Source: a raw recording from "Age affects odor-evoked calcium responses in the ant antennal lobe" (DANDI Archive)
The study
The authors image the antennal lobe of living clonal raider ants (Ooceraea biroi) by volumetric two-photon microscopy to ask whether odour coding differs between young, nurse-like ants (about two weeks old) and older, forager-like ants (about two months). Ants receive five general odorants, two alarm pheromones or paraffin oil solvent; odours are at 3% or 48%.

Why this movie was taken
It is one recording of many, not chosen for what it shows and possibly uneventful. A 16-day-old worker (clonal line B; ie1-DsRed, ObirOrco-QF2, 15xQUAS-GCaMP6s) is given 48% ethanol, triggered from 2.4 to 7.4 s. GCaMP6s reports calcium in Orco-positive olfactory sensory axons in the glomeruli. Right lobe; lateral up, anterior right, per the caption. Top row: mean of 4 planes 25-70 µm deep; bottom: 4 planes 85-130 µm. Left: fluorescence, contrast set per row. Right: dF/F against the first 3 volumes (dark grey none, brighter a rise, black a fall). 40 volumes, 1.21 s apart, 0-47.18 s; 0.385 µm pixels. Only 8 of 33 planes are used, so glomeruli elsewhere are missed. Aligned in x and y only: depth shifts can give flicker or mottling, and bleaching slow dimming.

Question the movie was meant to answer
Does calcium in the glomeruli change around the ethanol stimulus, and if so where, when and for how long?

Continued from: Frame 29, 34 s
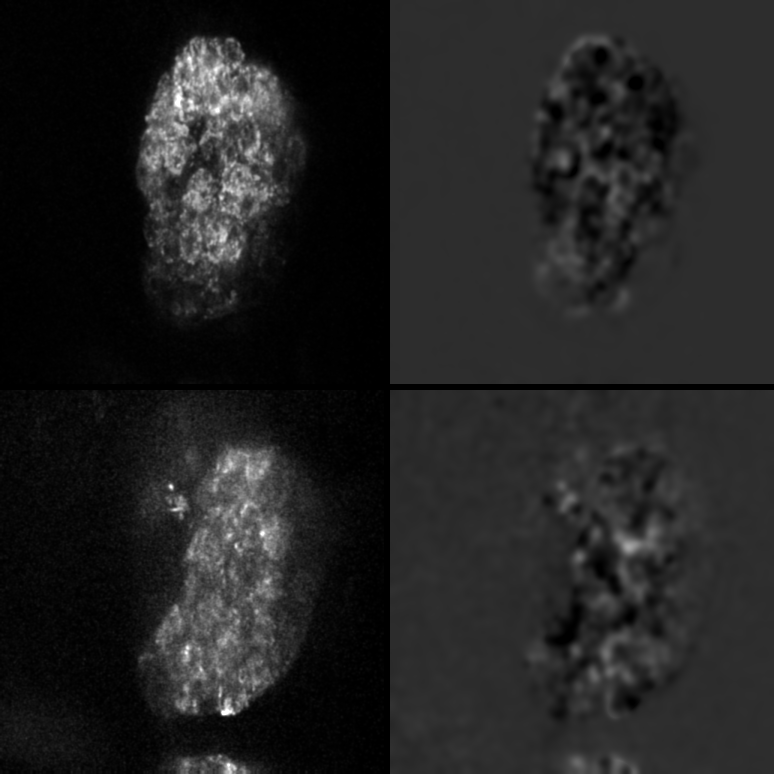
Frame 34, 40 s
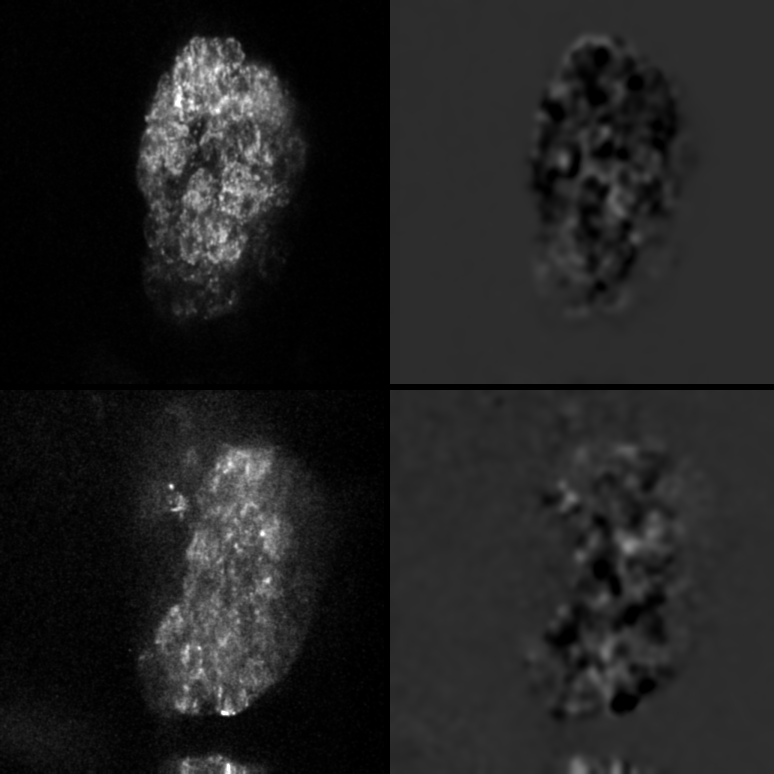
No glomerulus shows a new ethanol response about 32.5 s after the trigger closes, and the Orco axons have probably stopped carrying a measurable odour signal. The superficial terminals stay mottled and slightly below baseline, with no return of the lateral rise, and the deep average is also at or just below baseline.

The deep slab changes unevenly. Around 38 s a glomerulus-sized patch at its anterior-medial edge turns black, and a neighbour that had been darkening becomes nearly black by 40 s, while the posterior-medial oval becomes smaller. Central patches also darken again after easing at 36 s. Local silencing of sensory neurons could dim a glomerulus, but such late, opposed changes at two edges fit a tilting or deforming lobe better. This strengthens the uneven-deformation reading from 34 s.

A weak, diffuse rise remains near the former anterior spots. It broadens without brightening at 36 s, then holds at about the same level, so its earlier decay has slowed or stopped. Structures displaced into the slab probably contribute to what is left.

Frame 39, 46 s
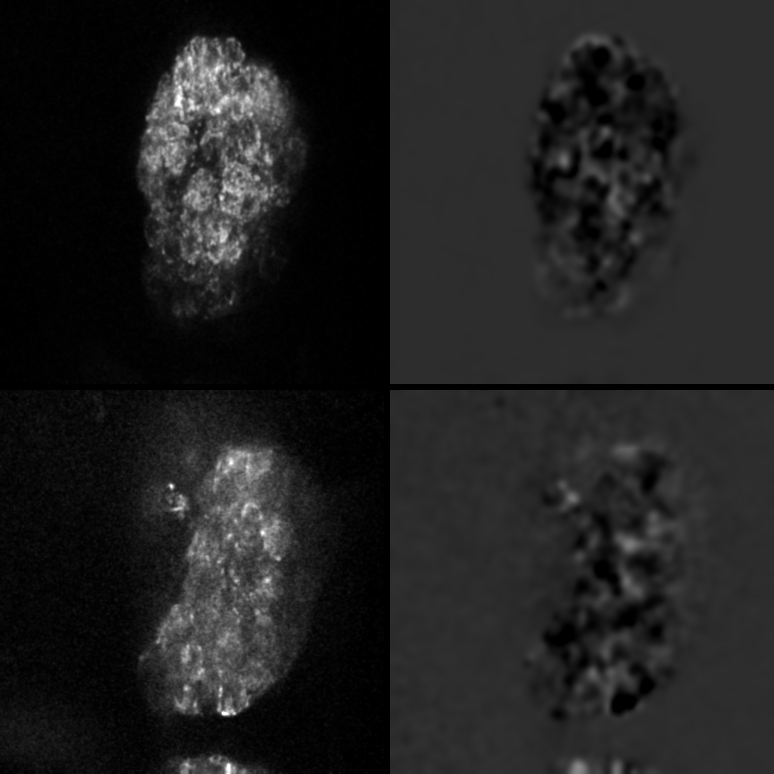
The Orco axons show no new odour input about 39 s after the ethanol trigger closes; the main event is another brief brain movement. At 42 s the superficial mottling nearly flattens into an even, slightly below-baseline signal. In the same volume the deep posterior-medial oval enlarges, the two black anterior-medial patches soften and tissue beyond the medial edge darkens. By 44 s most of this has reversed. Such coupled, opposite swings within one or two volumes fit a tilting lobe, as suggested at 40 s, better than sensory neurons being silenced and released.

The 42 s volume probably lies near the superficial slab's baseline depth, yet the lateral rise is absent, so its earlier loss was probably a real fall in calcium. The even dimming left there is probably mostly bleaching. The deep average stays about 6% below baseline, so the broad deep rise is gone as well. A weak deep anterior remnant persists without a clear time course; within this interval it fits a displaced structure as well as calcium.

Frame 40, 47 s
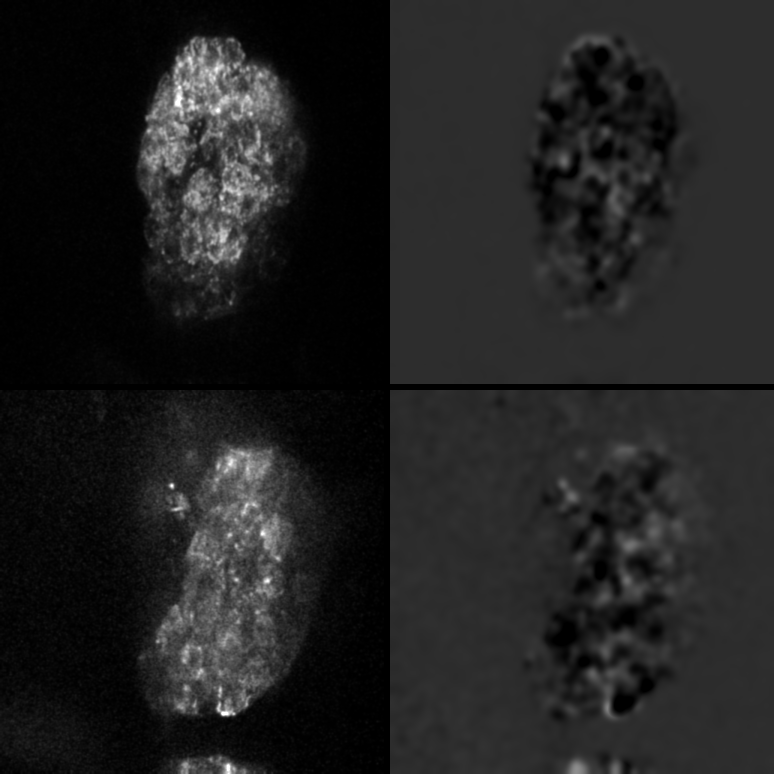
The Orco axons end the recording without renewed odour input, about 40 s after the ethanol trigger closes. The superficial terminals barely change and stay mottled, mostly below baseline, with no lateral rise.

The deep slab also changes little: its glomeruli keep their arrangement, the black posterior-medial oval becomes rounder, and a thin light rim strengthens beside the black anterior-medial patch. Paired gain and loss at one border fits a displaced glomerulus better than silenced sensory neurons. The weak anterior remnant broadens a little, no more than its earlier flicker.

Over the whole recording, ethanol probably drove two phases of input. Superficial lateral and posterior-lateral glomeruli rose from about 5-6 s, peaked at 7-8 s and returned to baseline by about 18 s. Much of the deep slab rose from 7 s, was highest at 12-16 s and was back to baseline on average by about 33 s. Movement makes the exact deep glomeruli uncertain, and this trial alone cannot show whether the same ones would respond again.

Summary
Odorant opens receptor-Orco channels in the ant's antenna, and the sensory axons carry the resulting spikes to glomeruli in the antennal lobe. GCaMP6s reports calcium in those axons, so it shows the lobe's input rather than its output.

At rest the axons outlined several glomeruli as bright rims. Superficial lateral and posterior-lateral glomeruli rose faintly at 5 s and clearly by 6 s, peaked about 30-40% above baseline at 7-8 s, had roughly halved by 12 s and reached baseline by about 18 s. The centre stayed flat or slightly dark. Vapour travel and sensor lag probably explain the late onset; vapour clearance and calcium removal probably explain the fall.

Deep terminals rose later and more broadly: about 11% above baseline on average at 7 s, 21% at 8 s and up to 26% at 12-16 s, then down to baseline by about 33 s. Two compact anterior spots followed a similar course and left a weak remnant. Repeated brain movement and deformation distort the deep pattern, but it stayed broadly similar while its brightness fell, so the broad signal is probably mostly calcium. Later superficial dimming is probably mostly bleaching.

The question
Largely yes. Calcium probably rose in superficial lateral and posterior-lateral glomeruli from about 5-6 s, during the 2.4-7.4 s trigger, and outlasted it by about 10 s. The 6-8 s frames show the rise best, because it stayed in place while the rims remained sharp from 5 to 6 s; the 12-18 s frames show its loss. The deep slab rose from 7 s, mostly after the trigger closed, and outlasted it by about 25 s; movement prevents naming individual deep glomeruli. In another 48% ethanol recording of this ant, and in one from each of two other young ants, the lateral superficial region also rose at about 6-8 s; a broad, delayed deep rise appeared in only one of these three. An alarm pheromone (48% 4-methyl-3-heptanone) given to this ant raised only a few compact spots, so odour delivery alone does not explain the pattern. Without a solvent trial, ethanol is the probable rather than the proven cause, and glomeruli outside the eight planes could have responded unseen.

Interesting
1. Neighbouring superficial glomeruli rose together while the centre did not. Ethanol-sensitive receptor channels may cluster, or this high dose may recruit broadly tuned ones. Confidence in the regional pattern is fairly high, because it recurred in the other ethanol recordings; confidence in its cause is low. Trials at 3% and 48% with solvent controls and three-dimensional registration would test it.

2. The deep rise started later and lasted many seconds longer than the superficial one. Those sensory neurons may be less sensitive, may keep firing, or may clear calcium slowly. In Drosophila, sensory axon terminals can also keep raised calcium after an odour ends (PMC5960692). Confidence that it is mostly calcium is moderate, because it was absent in this ant's other ethanol recording, one lasting spot sits on a bright punctum and the lobe deforms. A calcium-insensitive reference in the same axons would expose movement, and antennal recordings alongside measured odour clearance would test sustained firing.

3. Some glomeruli have bright rims, while one looked evenly filled. Orco axons may end mainly in the outer shell and leave the core to other neurons, with exceptions. Confidence in the rims is high, but the filled look changed with depth. Fine z-stacks with synaptic and projection-neuron labels would separate arrangement from sectioning.

